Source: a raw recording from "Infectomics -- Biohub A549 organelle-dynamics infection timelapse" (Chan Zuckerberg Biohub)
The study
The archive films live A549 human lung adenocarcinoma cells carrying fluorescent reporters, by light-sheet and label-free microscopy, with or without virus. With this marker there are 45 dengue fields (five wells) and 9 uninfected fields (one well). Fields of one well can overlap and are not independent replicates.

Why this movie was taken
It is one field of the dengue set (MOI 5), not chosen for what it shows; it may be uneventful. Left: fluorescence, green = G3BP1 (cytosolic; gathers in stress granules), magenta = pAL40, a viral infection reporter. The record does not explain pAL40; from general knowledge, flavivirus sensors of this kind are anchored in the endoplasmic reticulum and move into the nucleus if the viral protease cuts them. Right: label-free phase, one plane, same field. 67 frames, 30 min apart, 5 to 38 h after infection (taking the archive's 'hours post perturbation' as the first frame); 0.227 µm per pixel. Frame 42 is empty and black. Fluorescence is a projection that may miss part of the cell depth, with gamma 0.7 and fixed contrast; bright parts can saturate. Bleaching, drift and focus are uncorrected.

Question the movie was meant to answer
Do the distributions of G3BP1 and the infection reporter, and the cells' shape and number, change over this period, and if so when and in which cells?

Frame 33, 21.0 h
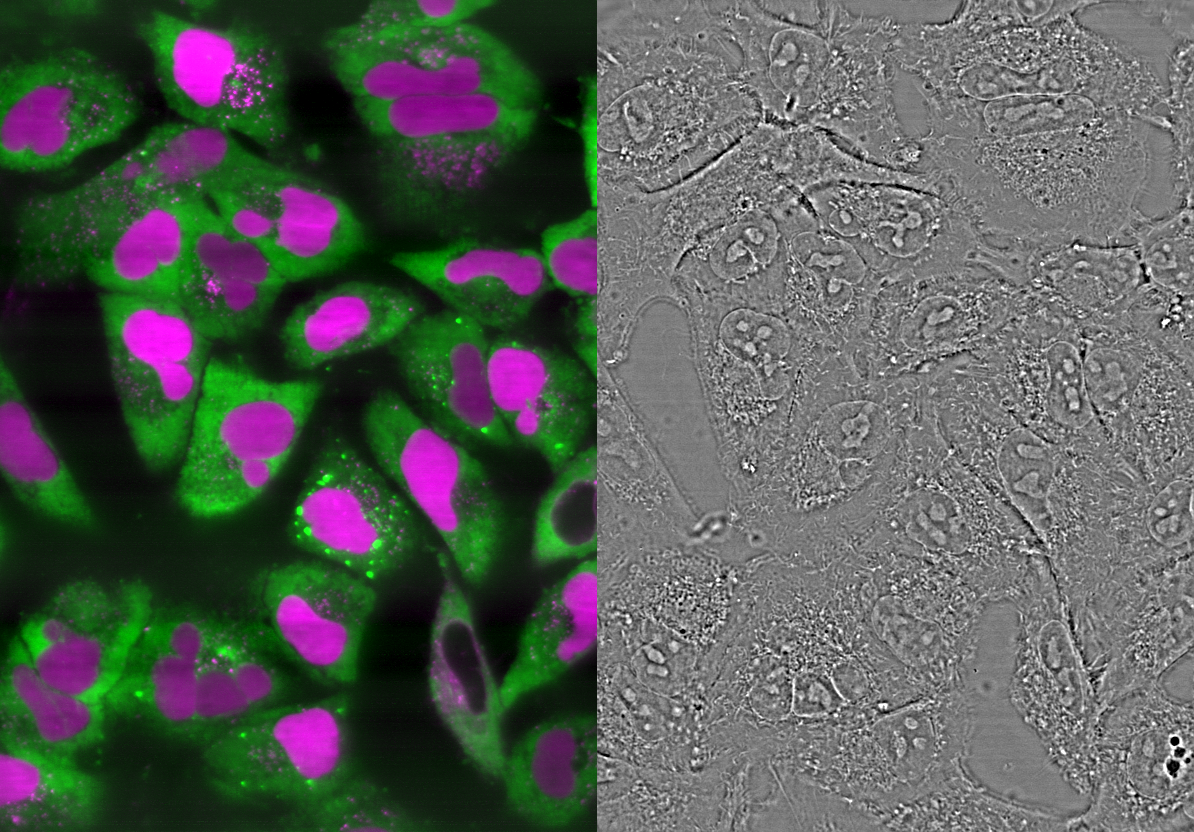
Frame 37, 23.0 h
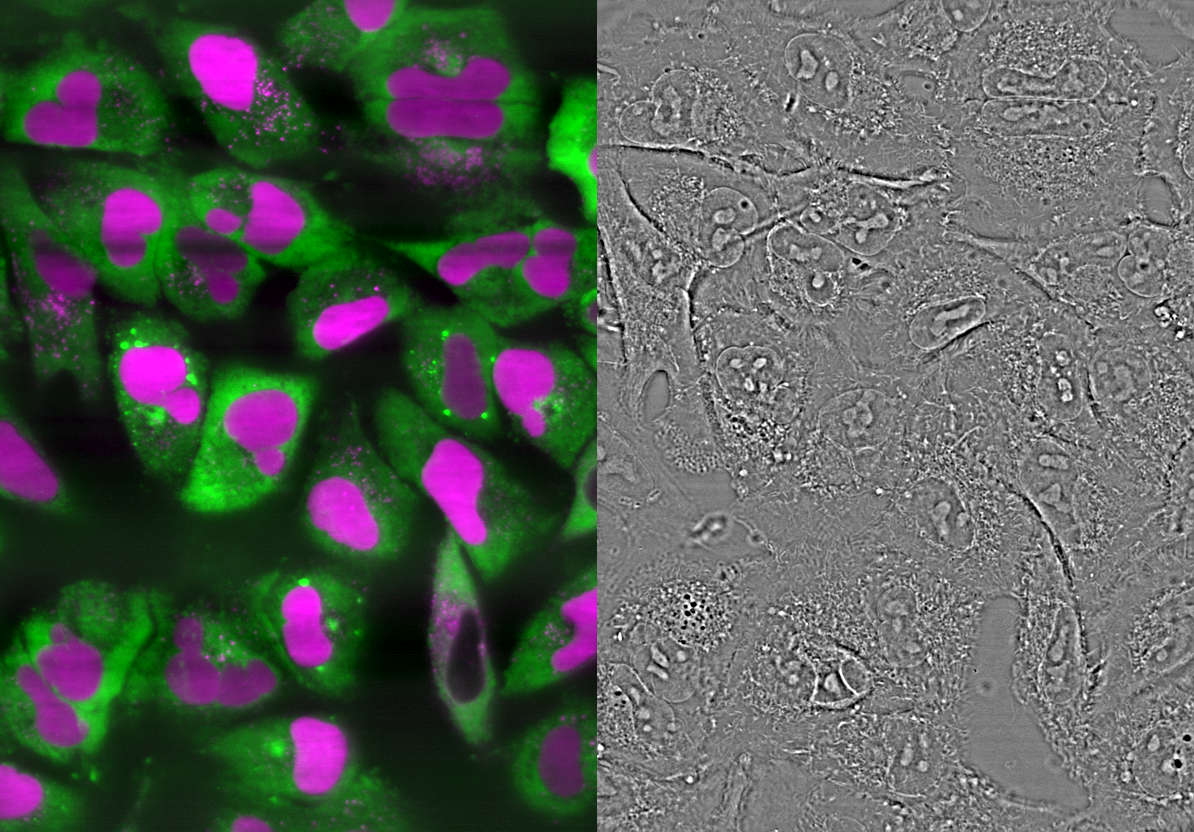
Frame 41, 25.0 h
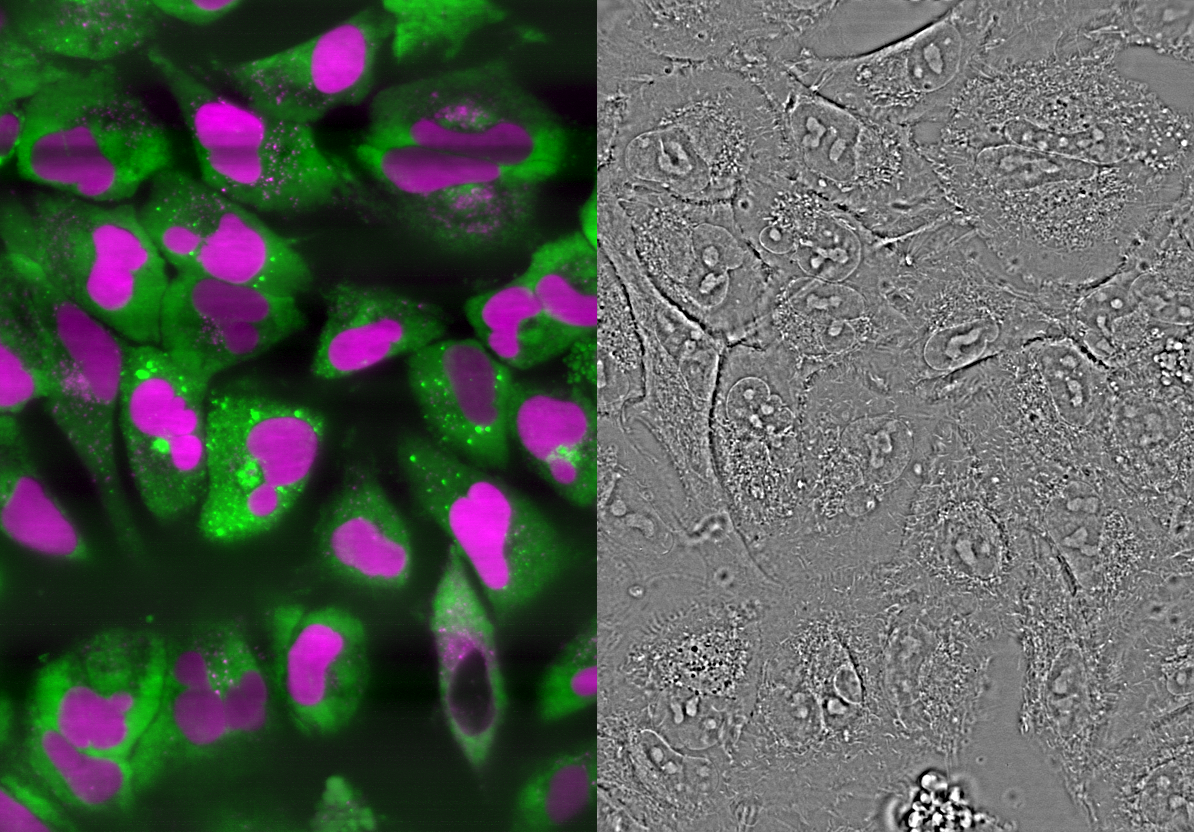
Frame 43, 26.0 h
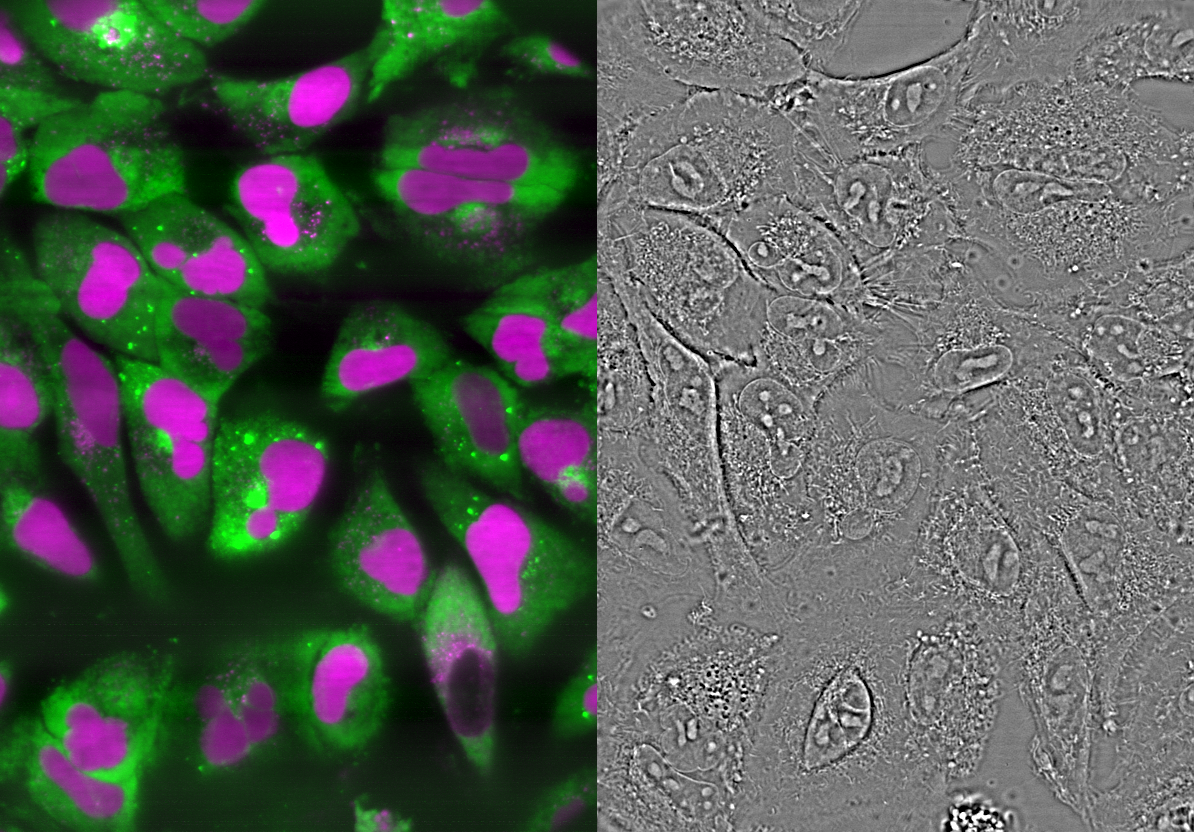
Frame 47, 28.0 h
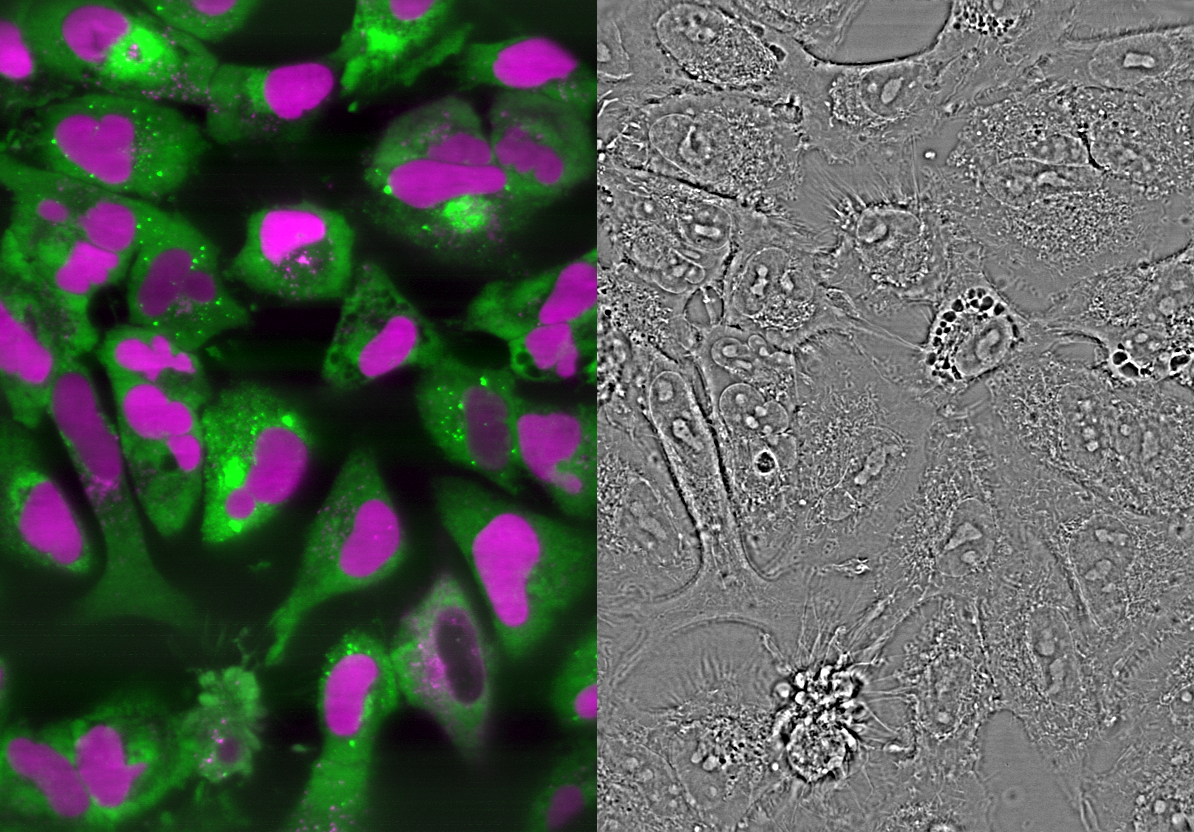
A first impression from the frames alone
Stress granules form, dissolve and form again in the same pAL40-positive cells, out of step with neighbours. Seen: in the stacked-pair cell, G3BP1 condenses at 20.0 h, is diffuse from about 22.5 h, and condenses again from 29.5 to 32 h. The micronucleated cell condenses at 24.5 h, passes through a large juxtanuclear body to mostly diffuse G3BP1, then forms many small granules again by 35 h. Established: in hepatitis C infection, PKR and the GADD34/PP1 phosphatase drive granule oscillation, whereas dengue is usually described as blocking granules. Inference: viral suppression is incomplete in some cells and the stress pathway is slowly relaxational, with onsets roughly ten hours apart. Only two cells show repeats, so a true oscillator is not shown.

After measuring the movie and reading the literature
Stress granules come and go twice in dengue-infected cells
In a few dengue-infected lung cells, clumps of the stress-granule protein G3BP1 appeared, vanished for hours and appeared again, each cell on its own schedule, while two uninfected fields showed no such clusters.

First, what could not be tested: these files hold one granule marker and a projection, with no translation readout, no eIF2alpha phosphorylation and no perturbation. The mechanism offered by the first reader is therefore untested; only the coming and going of G3BP1 clumps is seen.

That part is right for both cells named. In the upper stacked cell, evenly spread G3BP1 condenses within one 30-min interval at 20.0 h, reaches 19 bright granules, is diffuse from 22.5 h, and condenses again from 29.5 to 32.0 h. The micronucleated cell condenses at 24.5 h, keeps a large juxtanuclear body, and forms small granules again from 35 h. The lower stacked cell seems by eye to repeat too, but the counts support this only weakly. Four neighbours start at 20.0, 21.5, 22.5 and 24.5 h.

Simple artefacts fit poorly. Nuclear edges are as sharp at frames 37, 40 and 49, in the diffuse interval, as elsewhere; neighbouring cells show crisp granules in the same frames; a second, drift-corrected tracker finds the same episodes. The projection may not cover the whole cell, so z-stacks would be needed to close that question. A field shift near frame 41 could colour onsets at frame 40, including the micronucleated cell's first.

Clusters of granules are near zero before 15 h in four infected wells, rise to about three per field, and are absent from two uninfected fields, which come from one well. Recurrence is rarer: 42 of 61 tracks were flagged with any episode and 11 with two. Of nine flagged repeats inspected, four are clear, two in this movie and one each in B2 and A3; none in B1. Durations run from about 2.5 to 13 h, which does not suggest a fixed period. Some cells with dim nuclear reporter also form granules. The tracker could not be run on controls, whose nuclei lack the reporter.

The best reading is recurrent, asynchronous stress-granule formation in some infected A549 cells. Two episodes cannot show an oscillator, and a separate late stress is a serious rival, because the upper cell becomes vacuolated two hours after its second episode.

The behaviour is already in print. The nearest paper opened says that earlier work found a few sporadically oscillating granules in dengue-infected Huh7 cells, and itself finds none in fixed Huh7 and a block on induced granules; the earlier paper could not be opened. What is left is the cell line and the apparent frequency of granules: a new case of a known kind.

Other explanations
1. Focus or projection loss: the projection may not span the cell, so granules moving out of the covered depth could seem to vanish. Against: stable nuclear edges where measured, sharp neighbours, loss of all granules together for seven hours with the cytoplasm evenly refilled. Not formally excluded without z-stacks; about 0.05.
2. Identity swap: against, consecutive frames and a second tracker agree; about 0.03.
3. Imaging or stage-jump stress: against, asynchronous onsets, most away from the jump, no clusters in the controls. It may contribute to onsets at frame 40 (the micronucleated cell and another cell with 15 puncta); about 0.07. Controls were not checked for the same jump.
4. Two separate stresses rather than one recurrent loop, the second being late damage: the upper cell is vacuolated from frame 59, two hours after its second episode ends. Cannot be excluded with two episodes; about 0.35.
5. G3BP1 bodies that are not canonical stress granules (RNase L or paracrine bodies, viral bodies): not separable with one marker; about 0.25. The juxtanuclear mass is a different structure.
4 and 5 are sub-readings of a real recurrence, so the numbers overlap.

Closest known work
Nearest opened: PMC5225315 (Roth 2017). Same: it states that earlier work found that DENV infection of Huh7 cells 'induced few sporadically oscillating SGs'. Differs: its own Huh7 data, fixed and stained for eIF3B, show no detectable granules in DENV infection and suppression of arsenite-induced granules. Left as new: live recurrence in A549 at MOI 5, in a few clear cells, and granules in all four infected fields opened.
PMC3873964 (Ruggieri 2012, 'Dynamic oscillation of translation and stress granule formation mark the cellular response to virus infection'): tried, not in the open collection; known here only from its title and the sentence above. It is the direct precedent.
PMC3509664 (review, opened): cites the 2012 work for PKR in granule formation in HCV; the passages read do not describe dengue oscillation.
Search abstracts only, not opened: PMC8976915 (paracrine granule-like structures in virus-exposed cultures), PMC6613768 (Zika disrupts arsenite-induced granules), PMC6399301 (circadian variation in granule formation).

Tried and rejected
Local-threshold spot area: dominated by nuclear and cell edges, roughly 15-43 permil even in uninfected cells; does not separate conditions early. Weak-contrast puncta: main 138 rising to 209, uninfected 112-188 late; poor separation. Strict puncta: 68-88 per 10,000 square micrometres at frame 67 in the four infected fields (71, 88, 71, 85) and 1-3 in the uninfected, although uninfected values reach 19 in early frames. A check returned nothing and a check crashed; unused. The first tracker lost cells around the frame-41 jump; drift correction was added.
The 99th-percentile/median ratio goes against the second episode of the micronucleated cell (higher in the interval, up to about 3.6, because of the juxtanuclear body, than in the second episode) and of the lower stacked cell; it supports both episodes of the upper cell.
Flagged repeats not accepted after inspection: the left neighbour in the main movie (few late puncta); a B2 cell whose first episode may be granules of the cell above; one A3 case that is weak; both B1 cases, with a short gap filled by a juxtanuclear body or with edge puncta. Two flagged cases, one in B2 and one in A3, were not viewed. Reporter and green both dim late (nuclear magenta 0.73 to 0.47 in the upper cell), so bleaching or loss is possible; puncta were scored relative to the local signal.

